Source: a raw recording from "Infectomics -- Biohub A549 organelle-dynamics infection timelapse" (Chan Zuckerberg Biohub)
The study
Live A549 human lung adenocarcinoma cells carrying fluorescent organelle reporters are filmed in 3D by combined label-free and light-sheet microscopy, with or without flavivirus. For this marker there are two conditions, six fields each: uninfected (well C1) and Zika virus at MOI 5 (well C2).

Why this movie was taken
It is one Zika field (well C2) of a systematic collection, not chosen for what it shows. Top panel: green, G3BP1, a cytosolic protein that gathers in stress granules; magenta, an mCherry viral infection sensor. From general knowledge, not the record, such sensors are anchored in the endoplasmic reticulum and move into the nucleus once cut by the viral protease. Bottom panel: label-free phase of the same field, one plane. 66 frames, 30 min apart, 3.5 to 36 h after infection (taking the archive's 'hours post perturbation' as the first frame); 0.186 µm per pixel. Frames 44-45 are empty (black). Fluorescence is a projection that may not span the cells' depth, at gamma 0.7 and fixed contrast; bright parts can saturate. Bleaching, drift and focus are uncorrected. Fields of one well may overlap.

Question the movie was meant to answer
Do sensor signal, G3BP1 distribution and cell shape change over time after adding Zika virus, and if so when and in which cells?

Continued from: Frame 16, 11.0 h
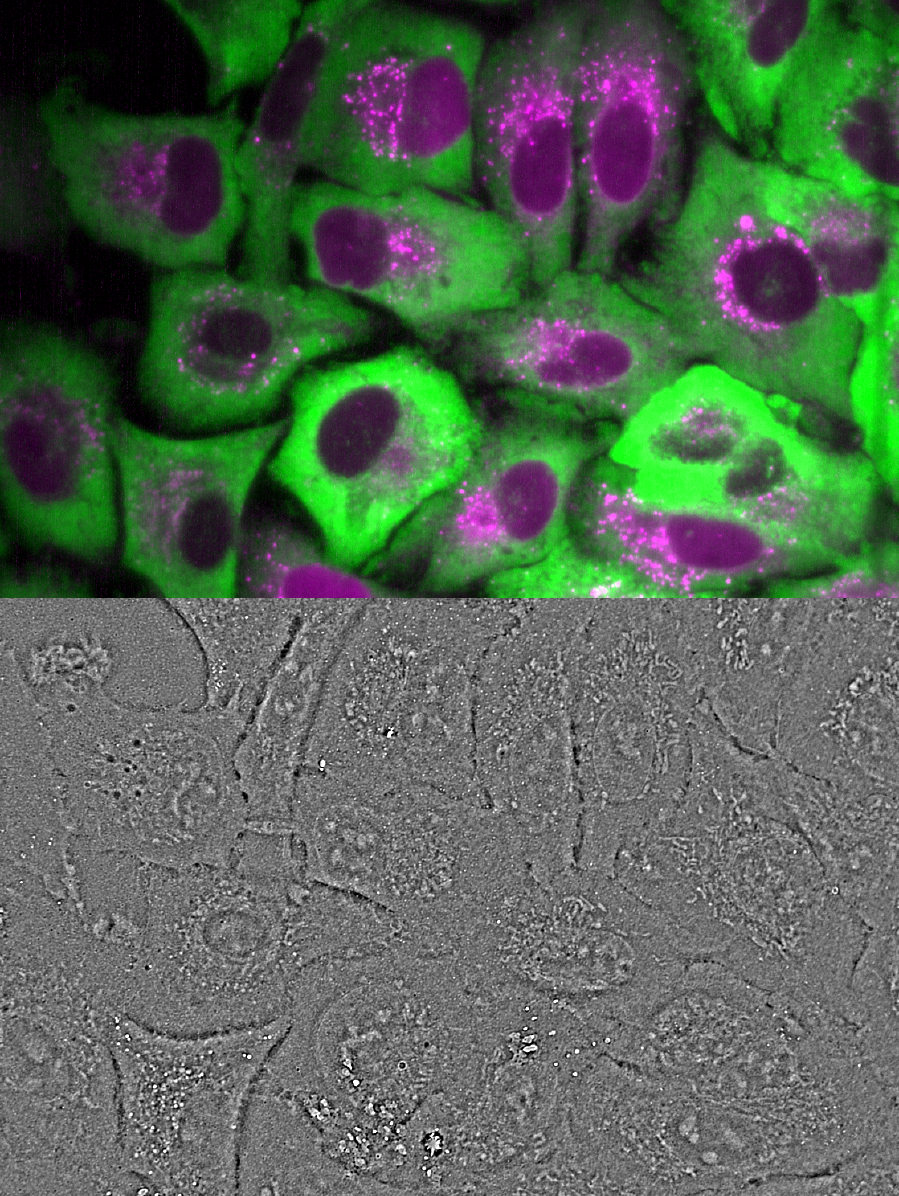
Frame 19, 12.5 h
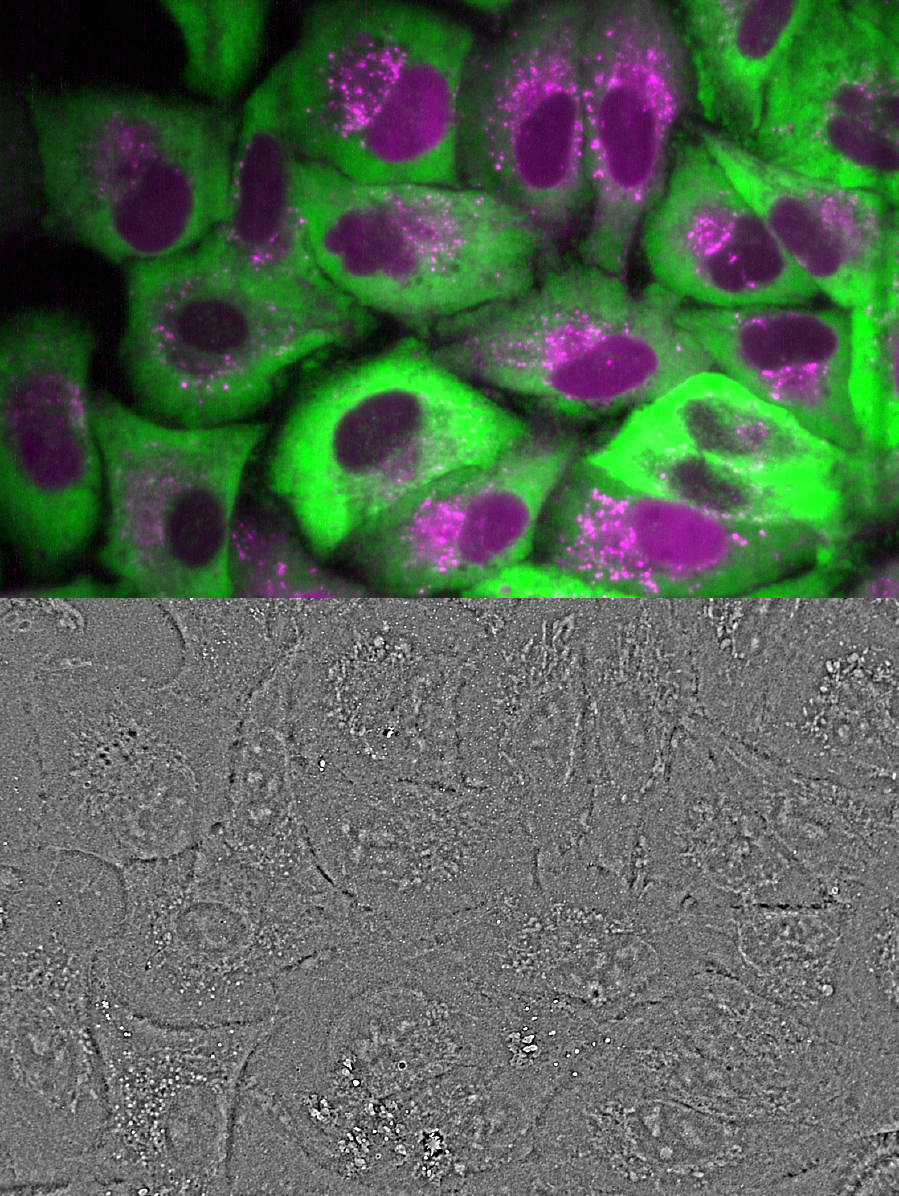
The large cell on the right with the ring of coarse sensor puncta divides. At 11.5 h it has pulled in to a sharply edged diamond with no nuclear void. By 12.0 h there are two daughters, and by 12.5 h both have spread, with reformed nuclei and puncta mainly on the sides away from each other. Their nuclei remain sensor-poor, like their mother's, so mitosis alone need not load the nucleus with mCherry.

The nucleus beneath the high-G3BP1 daughters continues to brighten, by more than half in 1.5 h, and is now broader, which argues against compaction concentrating the signal. The two sisters from the central mitosis also begin to rise together, modestly, after holding their mother's level since birth. The cell left of the small upper pair has levelled off after its earlier gain, and the pair's nuclei are no brighter, perhaps dimmer, so a field-wide imaging change is unlikely. Early viral cleavage is now plausible in the cell beneath the high-G3BP1 daughters and perhaps in the central sisters, but overlap and focus remain alternatives. G3BP1 stays diffuse; its pale specks mostly coincide with sensor puncta, so stress granules are not evident.

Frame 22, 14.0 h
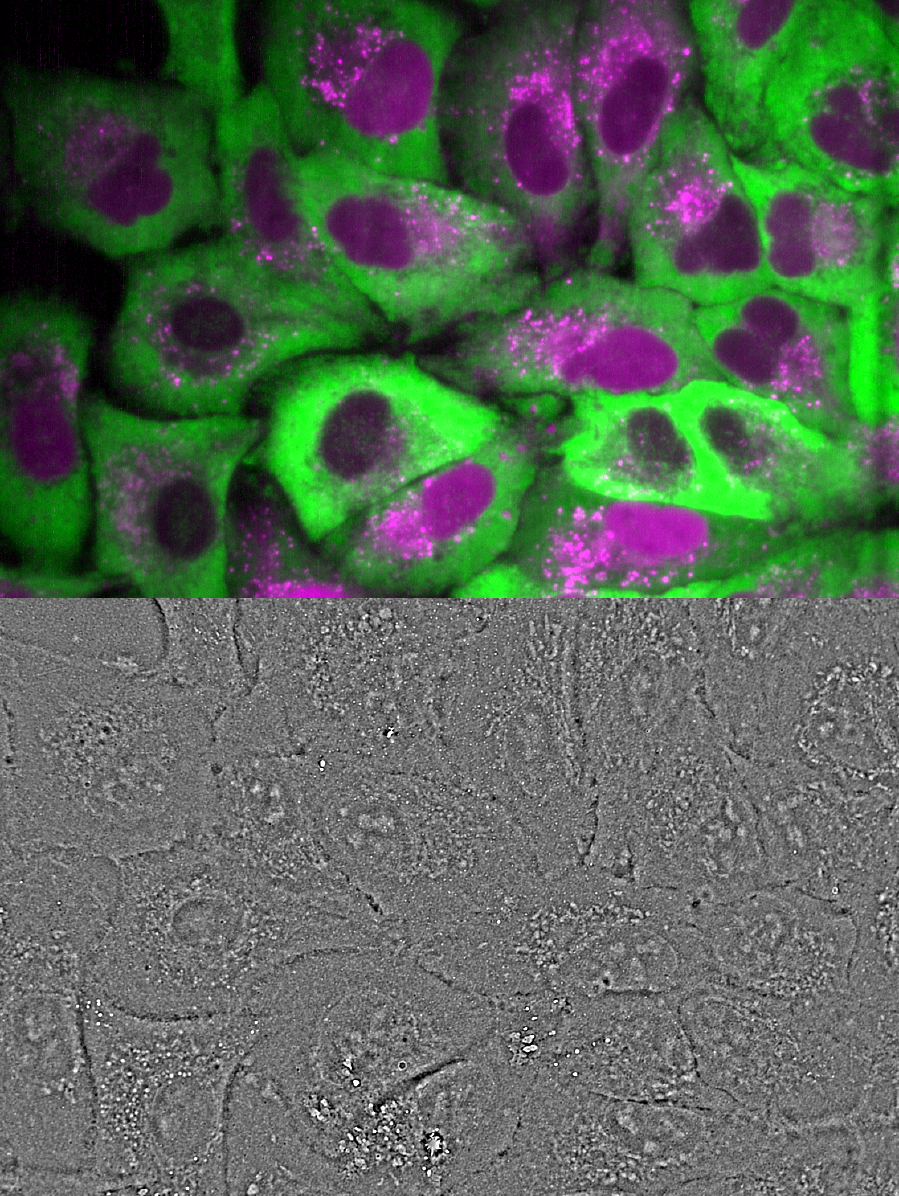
Zika protease activity now looks probable in a few cells, because the sensor is building up in particular nuclei rather than across the field. The nucleus beneath the high-G3BP1 daughters brightens further, although the daughters have drawn back from it, so overlap with them no longer explains its signal. The cell just above those daughters and the slender cell beside the large high-G3BP1 cell also gain even nuclear signal, each by about half between 12.5 and 14.0 h. These two are the sisters born in the central mitosis at 8 h, so their matched timing suggests that their mother was already infected, or both were infected soon after. Most other nuclei, including the upper pair's, do not rise comparably, which argues against a focus change. Uninfected fields of the same experiment show no such climb, so accumulating protease is the likeliest cause. A related dengue reporter begins to enter nuclei about 8 h after infection [PMC9640912]. Puncta persist, as expected if they are lysosomal rather than cleavable ER sensor.

Several sensor-poor interphase nuclei on the right become notched or two-lobed, some with indentations facing the puncta cluster. Centrosomal cytoskeleton probably presses on them; uninfected cells here have lobed nuclei too, so this is not a sign of infection. G3BP1 stays diffuse, so any protease-positive cells lack visible stress granules.

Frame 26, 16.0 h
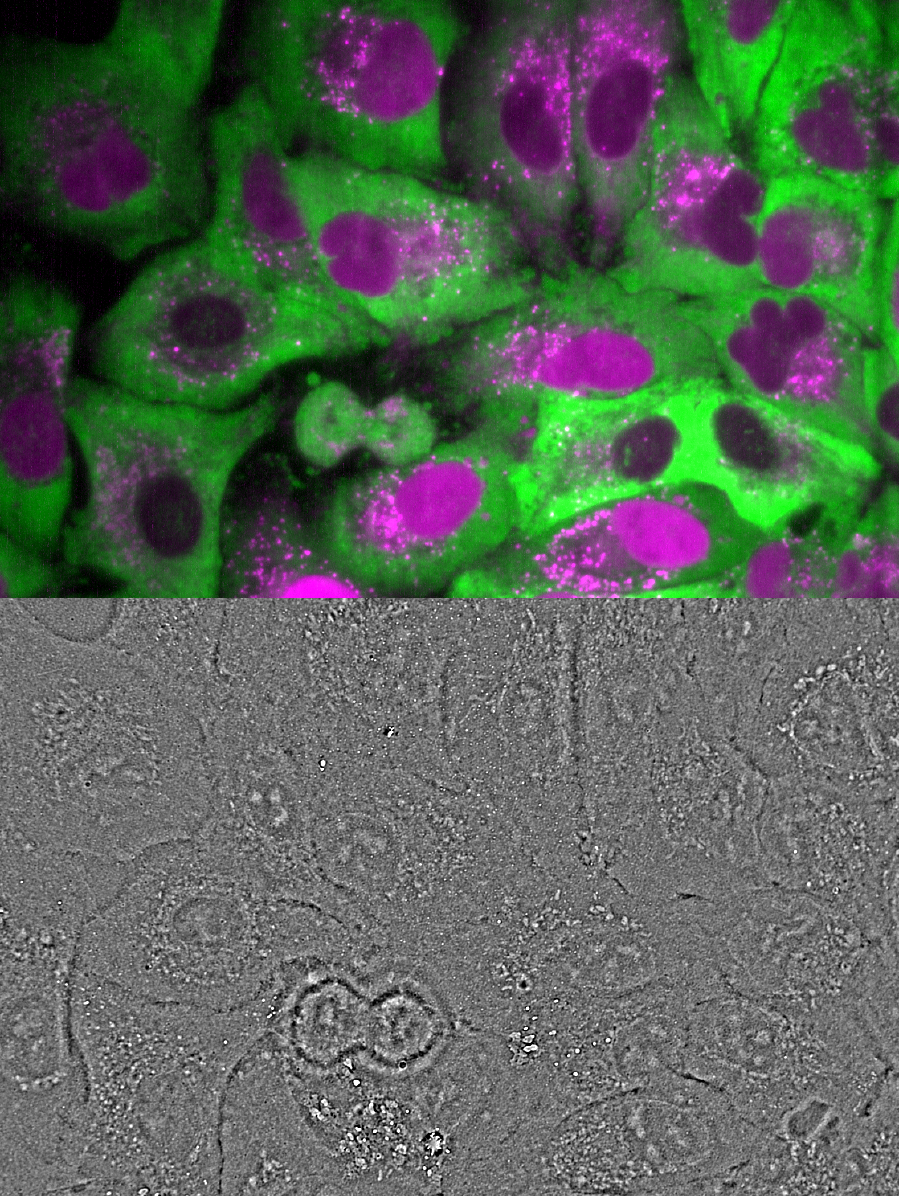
Viral protease activity now probably extends to more cells. The three candidate nuclei keep brightening: the slender cell's, its sister's above the high-G3BP1 daughters, and the one beneath them. Milder gains appear in both daughters of the open-edge cell, the upper-left one with a bilobed nucleus and the right-hand one with a newly notched nucleus, and in the right-hand lobed nuclei I had called sensor-poor. Dark nuclei in the left-hand cells and the high-G3BP1 daughters do not follow, so the rise is cell-specific, as asynchronous infection would produce.

Lobing deepens, most clearly in the right-hand cell whose nucleus now folds around its puncta cluster. In other work, Zika gathers cytoskeleton into cages around the nucleus [PMC10766649], so infection could contribute. Uninfected cells in this experiment carry notched and lobed nuclei too, however, so lobing is not evidence of it.

The large high-G3BP1 cell, which was spread with a sensor-poor nucleus at 15.5 h, is in cytokinesis by 16.0 h, two rounded lobes joined at a furrow. Its G3BP1 looks dimmer, probably because rounding lifts it beyond the projected depth. G3BP1 elsewhere stays diffuse, without clear stress granules.

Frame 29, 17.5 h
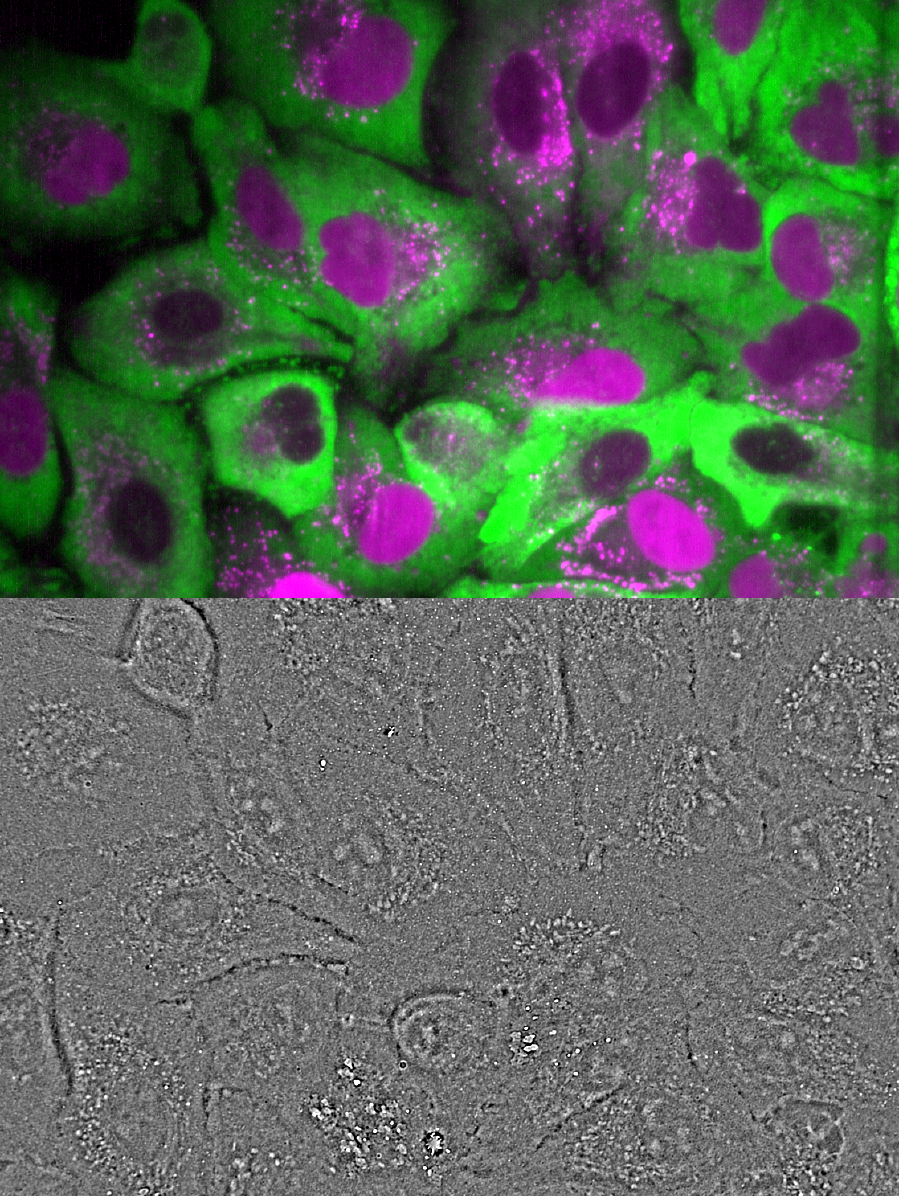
The large high-G3BP1 cell finishes cytokinesis, and by 16.5 h its two daughters have re-attached, with bright G3BP1 and sensor-poor nuclei. The recovered G3BP1 supports the earlier reading that rounding, not protein loss, dimmed the mother. The dark nuclei again show that mitosis need not load mCherry. The daughters then diverge. The left one spreads flat and its nucleus becomes deeply indented, while the right one is drawn into a spindle at 17.0 h and is compact and domed by 17.5 h. It may be crowded against the slender cell, so this is not yet cytopathic.

The right-hand multilobed nucleus loses its deep folds and elongates beside its puncta, so lobing is at least partly reversible, as shifting cytoskeletal forces would allow.

The nucleus above the high-G3BP1 daughters and that of the right-hand open-edge daughter each gain another third in sensor signal, while the left-hand nuclei stay dark. The first persistent G3BP1 dots appear at 16.5 h, a few in a cell at the lower right edge with a sensor-labelled nucleus. They lie among its juxtanuclear puncta and remain at 17.0 and 17.5 h, so they may be small stress granules or G3BP1 held in vesicles. Elsewhere G3BP1 is diffuse; fine specks by the left daughter lie in the intercellular gap, so are probably membrane remnants.

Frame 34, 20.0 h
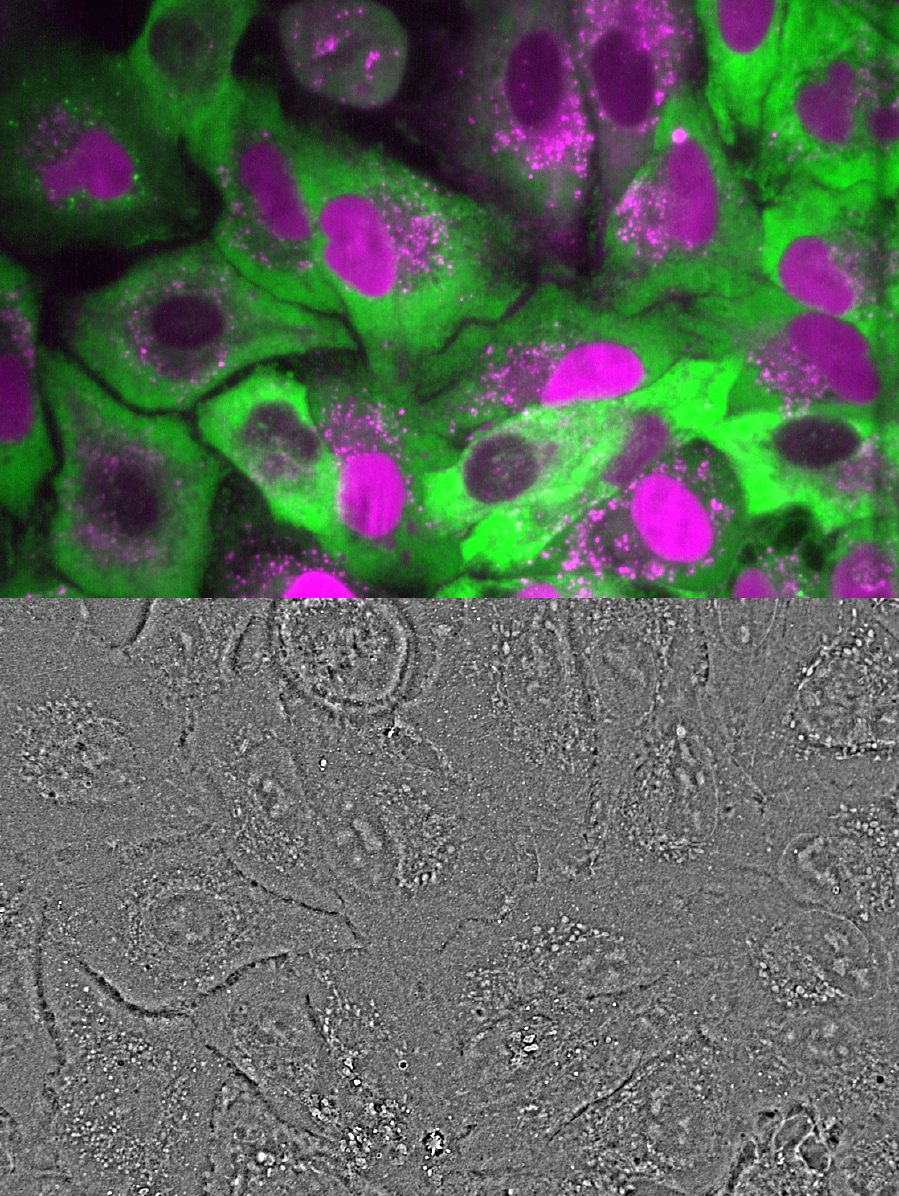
Infection reporting and cell division now seem to coexist. The cell left of the small upper pair, whose nucleus had gained sensor, enters mitosis: its nuclear mCherry breaks up by 19.5 h. By 20.0 h it is a sphere with a sharp phase rim, pale diffuse sensor and a few puncta, as expected once the envelope opens. If its earlier gain was cleavage, viral protease does not prevent mitotic entry.

The compact daughter beside the slender cell flattens, its nucleus broadening from 18.0 h as it spreads toward the high-G3BP1 neighbours, so its doming was transient, not cytopathic. Nuclear sensor keeps rising in the right-hand open-edge daughter and in the two right-hand sisters from the 12 h division, which were dark at birth and now brighten in step. Their nuclei also become smoother, again separating lobing from protease activity. One high-G3BP1 daughter of the earliest division joins them, its nucleus over half brighter than at 17.5 h, while its sister stays dark. The upper pair and left-hand nuclei stay comparatively dark.

G3BP1 dots persist in the lower-right cell, and sparse specks from about 18.5 h in the upper-left cell could be small stress granules or surface debris. Rounded G3BP1-poor voids with convoluted phase edges at the lower right could be vacuoles, or gaps beneath ruffling margins.

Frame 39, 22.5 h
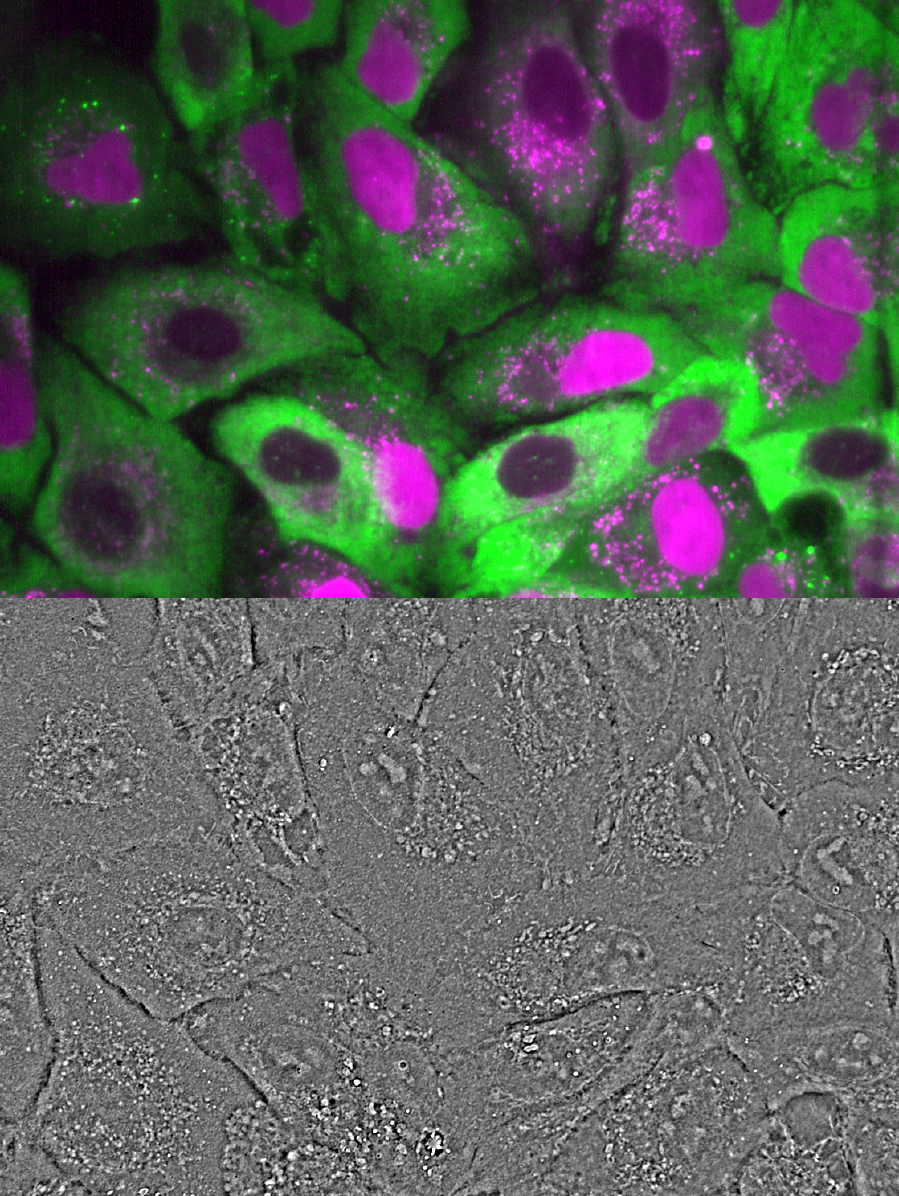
The upper cell completes mitosis, and both daughters quickly rebuild nuclear mCherry. They have separated by 20.5 h, and by 21.5 h have re-attached with evenly labelled nuclei at least as bright as their mother's. Daughters of dark-nucleus mothers, by contrast, were dark at birth, and those that brightened took hours. The label is therefore probably soluble, already-cleaved mCherry reimported once the envelope reforms, which strengthens the protease reading and shows that such a cell can finish dividing.

G3BP1 specks in the upper-left cell become brighter and more numerous around its sensor-positive nucleus. Persisting for hours, they now look more like small stress granules than surface debris, though G3BP1 held in lysosomes or autophagosomes is possible. Comparably bright nuclei elsewhere lack them, so cleavage is not routinely accompanied by visible granules. That fits fixed Zika-infected Huh7 cells at 24 h, where only a minority contain them [PMC6613768].

At the lower right, the G3BP1-poor voids give way to one large, smooth-edged void next to the cell that already carried bright G3BP1 dots. The slender cell left of the right-hand open-edge daughter also narrows and gains small voids with coarse phase texture. Vacuolation, known in Zika-infected cells, is plausible, but gaps under lifted margins remain possible.

